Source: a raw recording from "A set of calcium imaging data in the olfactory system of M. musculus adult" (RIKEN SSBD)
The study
In vivo two-photon GCaMP imaging of the adult mouse olfactory system, from sensory neurons to mitral/tufted cells, compares activity during nasal airflow (natural breathing, artificial sniffing or continuous flow) and during odors at several dilutions.

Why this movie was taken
It is one trial of a series using valeraldehyde or benzaldehyde with periodic or continuous airflow; two trials share this caption. It was not chosen for what it shows and may be uneventful. Here: valeraldehyde 1:100, periodic airflow, one artificial sniff per 0.6 s (inferred from labels and signals). Filmed: mitral/tufted cells of the olfactory bulb (dendrites in glomeruli, inferred); GCaMP variant not recorded. Both panels show the same 509 x 24 µm strip, 0.66 µm per pixel, enlarged 3x. Top: gray fluorescence, fixed contrast. Bottom: dF/F against the 47-52 s mean, blurred: black no change, red +30%, yellow +80%, white +150% or more, blue -25%, cyan -50%. 207 frames, 0.106 s apart, each the mean of 3 scans, covering 47.0-68.8 s of 76 s. Odor onset, about 54 s, is only inferred; its end is not given. No motion or bleaching correction, so movement or focus shifts can mimic signal; detector offset not subtracted.

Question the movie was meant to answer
Does fluorescence along the strip change during the trial, where, when and in which direction, and is any change related to the sniff cycle?

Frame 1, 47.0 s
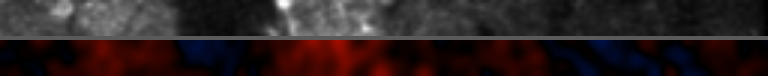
Mitral and tufted cells carry the output of the olfactory bulb. Each normally sends an apical dendrite into one glomerulus, where it receives glutamate from sensory axons that share one odorant receptor, while periglomerular and short-axon cells adjust or inhibit that drive. GCaMP reports calcium entering the dendrites through synaptic receptors and voltage-gated channels. Olfactory sensory neurons can respond to airflow pressure as well as odor [PMC7378796], so each 0.6 s artificial sniff may already deliver a pulse of input. The trial asks what valeraldehyde adds to this rhythm, and whether glomeruli are excited, suppressed or re-timed.

The strip seems to cross several glomeruli. Two brightly labelled, mottled patches, of a size that fits dendritic tufts, flank a dark gap that is probably poorly labelled tissue or a vessel. The compact bright spots may be juxtaglomerular tufted somata or thick dendrites, and fainter neuropil lies beyond the second patch.

The system is in its pre-odor, airflow-only state. Calcium is modestly above its own baseline mean, by about 11% in the second patch and 8% in the first, which would fit a sniff-driven input pulse. One frame cannot separate that from spontaneous activity or a focus shift. The slight dips lie in dim tissue, where noise weighs heavily.

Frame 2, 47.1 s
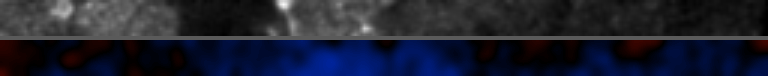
Calcium in the second glomerular patch swings from about 11% above its baseline mean to about 11% below it in one frame, while the first patch falls back to near its mean. A sniff-locked cycle could produce such a fall: between air pulses, sensory axons release less glutamate, and the dendrites' pumps and exchangers clear calcium.

The speed tests that explanation. Many GCaMP variants take a few hundred milliseconds to dim after calcium falls, so a 22-point drop in 0.1 s is brisk, though possible if a strong calcium drive has just stopped and the indicator is a fast one. The fall is weaker in the fainter neuropil and only about 3 points in the dark gap, and the tissue does not shift sideways. A small change of focus cannot be excluded. Active inhibition is possible but unsupported by one frame. The compact spot beside the first patch has a slightly dimmer centre, as expected for a soma whose nucleus excludes GCaMP. Only repeats every 0.6 s would support coupling to airflow.

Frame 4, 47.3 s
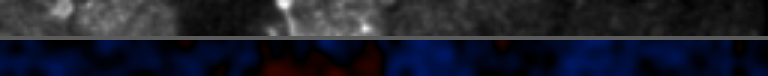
The second glomerulus regains calcium after a deepening trough. Its tuft falls further, to about 24% below its baseline mean, then within one 0.1 s frame returns to that mean. A fresh volley of glutamate from sensory axons, driven by an air pulse, could do this: calcium entry brightens GCaMP faster than clearance dims it.

The recovery is strongest within the tuft's borders. The adjoining neuropil turns upward in the same frame but is still about 7% below its mean, while the first glomerulus stays about 3% below. That favours unequal input to different glomeruli, as expected if sensory axons of different receptor types differ in airflow sensitivity, and makes a brightness change across the whole strip less likely. The rebound is uneven within the tuft, so a local focus shift may still contribute. The fall took at least two frames, as calcium clearance would. One trough and recovery does not yet establish a 0.6 s rhythm; a similar trough near 47.8 s would support it.

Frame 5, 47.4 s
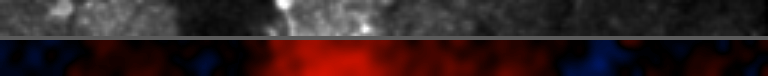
The dendrites of the second glomerulus keep taking up calcium, rising from near their baseline mean to about 21% above it across the whole tuft. The climb from the trough has now lasted two frames, about 0.2 s, as expected if sensory axons release glutamate over part of an air pulse and GCaMP integrates the resulting calcium entry. Odor is not yet expected, so airflow is the likely drive, though spontaneous bursting remains possible.

The adjoining neuropil rises nearly in step and about half as strongly, to roughly 9% above its mean nearest the tuft. The first glomerulus edges just above its mean, while a more distant stretch stays slightly below. The airflow-driven signal is therefore strongest in one glomerulus but not confined to it: neighbours may receive weaker drive, or out-of-focus light from the tuft may spill over. The tuft's bright processes brighten without sideways displacement, which argues against lateral movement but not a focus shift. A full cycle is still needed to show sniff-locking.

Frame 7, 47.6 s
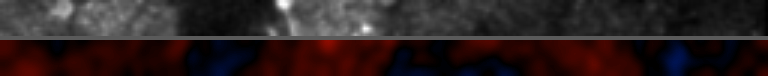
The second glomerulus passes its calcium peak and begins to fall. Its tuft crests at about 25% above baseline one frame later, then drops to about 8% within the next 0.1 s. Glutamate release from sensory axons is probably ending with the air pulse, so pumps and exchangers outpace calcium entry. The drop is brisk for GCaMP, so a focus shift may add to it, though the bright processes keep their positions and shape.

The neighbours share the cycle at different strengths. The adjoining neuropil crests in the same frame at about 14% and falls back to its mean. The first glomerulus reaches only about 8% and loses about half of it, falling more slowly. The distant stretch climbs weakly above its mean. Unequal sensory drive would explain these differences better than one strip-wide brightness change, but signals in the dim tissue are near noise.

The tuft is again above its mean and falling, as it was about 0.6 s ago. This fits sniff-locking, but it is only one cycle.

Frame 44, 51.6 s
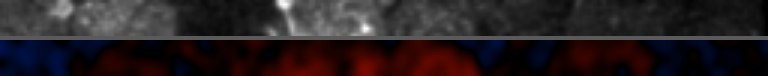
The second glomerulus is still cycling around its airflow-only baseline, with no sustained gain or loss of calcium after four seconds. Its tuft climbs from near its mean to about 20% above it within 0.1 s, stays there for about two frames, falls to about 20% below by 51.3–51.4 s, then returns slightly above its mean. Over the whole interval the cycle repeats every 0.60 s, about 24% either side of the mean. That matches the sniff period and makes airflow-paced sensory input the likely drive; in trials of this series with continuous airflow, the same glomeruli show no such pre-odor rhythm. Because the baseline averages over sniffs, the trough probably marks the pause between glutamate volleys and need not mean inhibition.

The adjoining neuropil rises and falls with the tuft at a little over half its amplitude. The first glomerulus, similarly bright at rest, swings only about 6% either side and crests slightly later, by about 0.05 s, which argues against a strip-wide brightness change and fits weaker airflow drive. The dark gap brightens briefly by about 18% near 49.3 s, independent of this rhythm, so it may hold active dendrites. The tuft's processes dim in place, although a sniff-locked change of depth remains possible.

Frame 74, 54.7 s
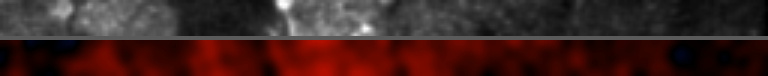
A third glomerulus, barely fluorescent at rest, bursts here, so the earlier reading of the dark gap as poorly labelled tissue or a vessel now looks less likely. Most of the gap, beside the first glomerulus, rises by about 33% at 52.9 s and again by about 40% at 54.0 s, then declines to about 13% by 54.7 s. The sharp borders and decay over several hundred milliseconds fit calcium clearance reported by GCaMP in one glomerulus's dendrites. It stays high while the second glomerulus falls, which argues against a shared focus shift. In other trials of this series the same patch responds strongly to benzaldehyde, which also supports a glomerulus.

The second burst falls near the inferred odor onset, but the first, of similar size, came 1.1 s earlier, and no other glomerulus has changed its behaviour. Spontaneous bursting is therefore more likely than valeraldehyde-driven input. Each burst starts as the second glomerulus climbs, so air pulses may help trigger them; yet the next sniff barely re-excites it, perhaps through refractoriness or inhibition, and its low baseline magnifies percentage changes.

The second glomerulus keeps its 0.6 s cycle, about 20–25% either side of its mean, so odor has not visibly altered its airflow-paced drive.

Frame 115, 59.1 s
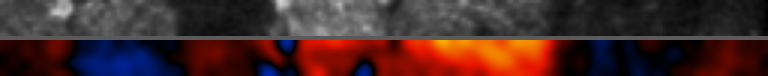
Valeraldehyde has probably now reached the epithelium, because the glomeruli change in quick succession from 55.6 s. The second glomerulus jumps first, to about 50% above baseline at 55.6 s and 95–110% by 55.7–55.9 s. The first follows 0.1 s later with a brief rise to about 50% that is gone within 0.5 s. The "adjoining neuropil" follows by 55.8–55.9 s, reaching 110–130%, and is better read as a fourth glomerulus: it has a sharp far border and resolves into fine dendritic strands as its calcium climbs.

Both strong responders then pulse every 0.6 s while their crests shrink, as expected if receptor neurons adapt or inhibition builds. By 58.5–59.1 s the second swings from about 10–20% to 70%, no longer dipping below baseline, and the fourth from about 25–30% to 90–100%. The second's crests lead the fourth's by about 0.1 s on every sniff. Odor may itself arrive in pulses: trials with continuous airflow keep this rhythm during odor.

The first glomerulus, after its brief excitation, sits about 3–10% below its mean throughout the cycle. Inhibition through periglomerular or short-axon cells could cause this, but loss of glutamate input is at least as likely: in other work, suppressed mitral and tufted calcium nearly always came with reduced glutamate [PMC8059884]. The third stays about 10–20% above its mean with one further burst at 57.9 s. A thin bright process at the near edge of the second glomerulus fades on its own timetable, so it may belong to another cell.

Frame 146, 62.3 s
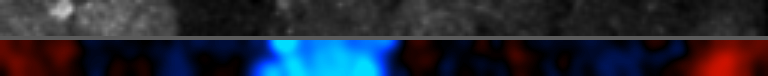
The second glomerulus has lost its odor response and almost all of its airflow rhythm. Its last crest, about 55% above baseline, comes at 61.2 s. Calcium then slides without rebound through more than a full sniff period, passing 30% below baseline at 61.8 s and reaching about 40–45% below by 62.3 s. The fall follows one smooth decay of about 0.3 s, as expected when drive stops and dendrites clear calcium. Odor has probably ended, because the fourth glomerulus stops responding on the same sniff and returns to baseline. Airflow has probably not stopped, because the fourth still swings weakly, by about 10% either way.

The likely cause is failed sensory drive after strong stimulation: receptor neurons may have adapted or entered depolarization block, or periglomerular cells may be inhibiting their terminals. The level is well below the airflow-only troughs of about 25–30%, so ongoing activity between sniffs has probably been silenced as well. Direct inhibition of the dendrites is possible but not required. Trials with continuous airflow show the same after-odor fall, so it does not depend on air pulses.

The first glomerulus climbs back from about 10% below to near its baseline and keeps its texture, and the second's dimming stops at sharp borders, which argues against a strip-wide focus change. Tissue at the far end, which has risen slowly throughout the odor, peaks about 20–25% above baseline at 62.0 s, and tissue beyond the first glomerulus reaches about 13%; these may be slow or disinhibited dendrites.

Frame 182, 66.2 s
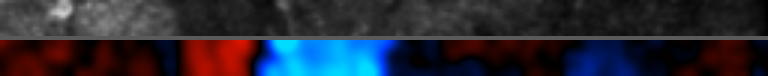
The third glomerulus fires another brief burst of calcium. It sits about 5–7% below its mean until 65.9 s, rises to about 23% above within one frame, peaks near 33% at 66.1 s and is already declining. The whole glomerulus rises together within sharp borders, suggesting a shared event: in other studies, tufted and mitral cells of one glomerulus share coincident long-lasting depolarizations driven by external tufted cells [PMC6709216]. The burst starts as the other glomeruli rise, so an air pulse may trigger it, but similar bursts occur under continuous airflow in other trials. Like the bursts at 52.9, 54.0, 57.9 and 60.7 s, it comes at no fixed time relative to odor, which favours spontaneous activity, perhaps modulated by odor, over an odor-offset response.

The second glomerulus stays suppressed at about 45–48% below baseline. Its rhythm was nearly flat from 62.5 to 65.3 s; from 65.4 s a faint cycle appears, and by 66.1 s it climbs to about 38% below, in phase with the fourth. Sensory drive is probably returning weakly. The first glomerulus has regained baseline and its own small sniff rhythm, and the far end's slow rise has ended.

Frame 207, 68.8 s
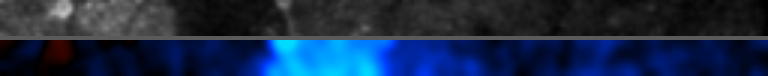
The second glomerulus is regaining its airflow rhythm while its calcium stays depressed. Over the last 0.6 s cycle its tuft climbs from about 45% below baseline to about 16–23% below within 0.2 s, then sinks back to about 41% below. Over four sniffs the crests rise step by step, from about 36% below to 34, 24 and 16% below, while the troughs barely differ, which fits sensory axons regaining pulsed release after adaptation or presynaptic inhibition. The swing is already more than half its airflow-only size, but the mean is still low, so recovery is incomplete when the movie ends.

The tuft's bright processes and spots brighten in place with each crest and the tuft's pre-odor texture returns, so lower calcium, and no lasting focus shift, probably explains most of their earlier fading. A small sniff-locked change of focus remains possible.

The fourth glomerulus swings from about 17% below baseline to near it, and the first and third rise more weakly in step. This near-synchrony leaves room for a shared movement component, but unequal amplitudes favour glomerulus-specific drive, and only the second is changing its amplitude. The third shows no new large burst, only a rise of about 8% at 67.8 s.

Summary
Sensory axons sharing one odorant receptor drive mitral and tufted dendrites within each glomerulus, and GCaMP reports the resulting calcium. During airflow alone, the second glomerulus cycled every 0.6 s, about 24% either side of its mean, while its neighbours swung less. The third glomerulus burst at 52.9 and 54.0 s.

Odor probably arrived about 55.5 s. The second glomerulus rose first, at 55.6 s, to about 100–110%. The first rose to about 50% for less than half a second, then sat 3–10% below its mean until about 61.7 s. The fourth followed by 55.8–55.9 s and reached up to about 150%. Both strong responders pulsed every 0.6 s for ten sniffs while their crests fell, by about half in the second and 40% in the fourth, as expected if receptor neurons adapt or inhibition builds.

After the crest at 61.2–61.3 s both responses ended, probably because odor had gone. The fourth returned to baseline. The second fell with a decay of about 0.3 s to 45–48% below baseline, was almost flat until 65.3 s, and regained more than half its rhythm by 68.8 s. Tissue at the far end rose slowly through the odor and peaked near 62.0 s.

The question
Yes. Fluorescence changes, and differently in each glomerulus: sustained excitation then long depression in the second (55.6–61.5 s, then to the end), a brief rise then mild suppression in the first, sustained excitation in the fourth (55.7–61.5 s), and irregular bursts in the third (52.9, 54.0, 57.9, 60.7 and 66.1 s, with a smaller one at 49.3 s).

Sniff-period modulation is clear before odor and throughout the responses. In continuous-airflow trials of this series the pre-odor rhythm is absent, so it depends on the air pulses. The rhythm during odor persists in those trials, so it may also follow pulsed odor delivery. Without an airflow trace, phase within the sniff is unknown.

Odor causation is well supported but stimulus times are not recorded: another trial with the same odor and periodic airflow gives the same sequence, and benzaldehyde gives a different one. The inferred 54 s onset is too early for this trial. Sideways movement was below a micrometre, and neighbours stayed steady while the second glomerulus dimmed, so a focus shift is unlikely to explain the depression.

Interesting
1. The second glomerulus stays depressed for over seven seconds after odor, while its sniff rhythm returns step by step. The depression recurs in all four valeraldehyde trials examined, with periodic or continuous airflow, but not as a lasting fall after benzaldehyde, although benzaldehyde also excites this glomerulus. Confidence that it is biological is high; bleaching would not depend on the odor. Receptor adaptation, presynaptic inhibition and direct dendritic inhibition remain open. Imaging sensory terminals and dendrites together, with GABA-B blockade, would separate them.

2. The third glomerulus bursts as a unit at irregular times before, during and after odor, and does so under continuous airflow too. Spontaneous external tufted cell bursting is more likely than an odor response to valeraldehyde. Confidence is moderate; no-odor trials, and glutamate-receptor or gap-junction blockade, would test it.

3. During odor the second glomerulus crests about 0.11 s before the fourth on all nine measured sniffs, but before odor the two crest together. A similar lead appears in the other three valeraldehyde trials. Odor therefore seems to re-time the fourth relative to the second, perhaps because their receptors differ in affinity or airflow sensitivity. Confidence in the lead is fairly high, although it is about one frame interval; its cause is unknown. Faster imaging across concentrations, aligned to recorded airflow, would test it.

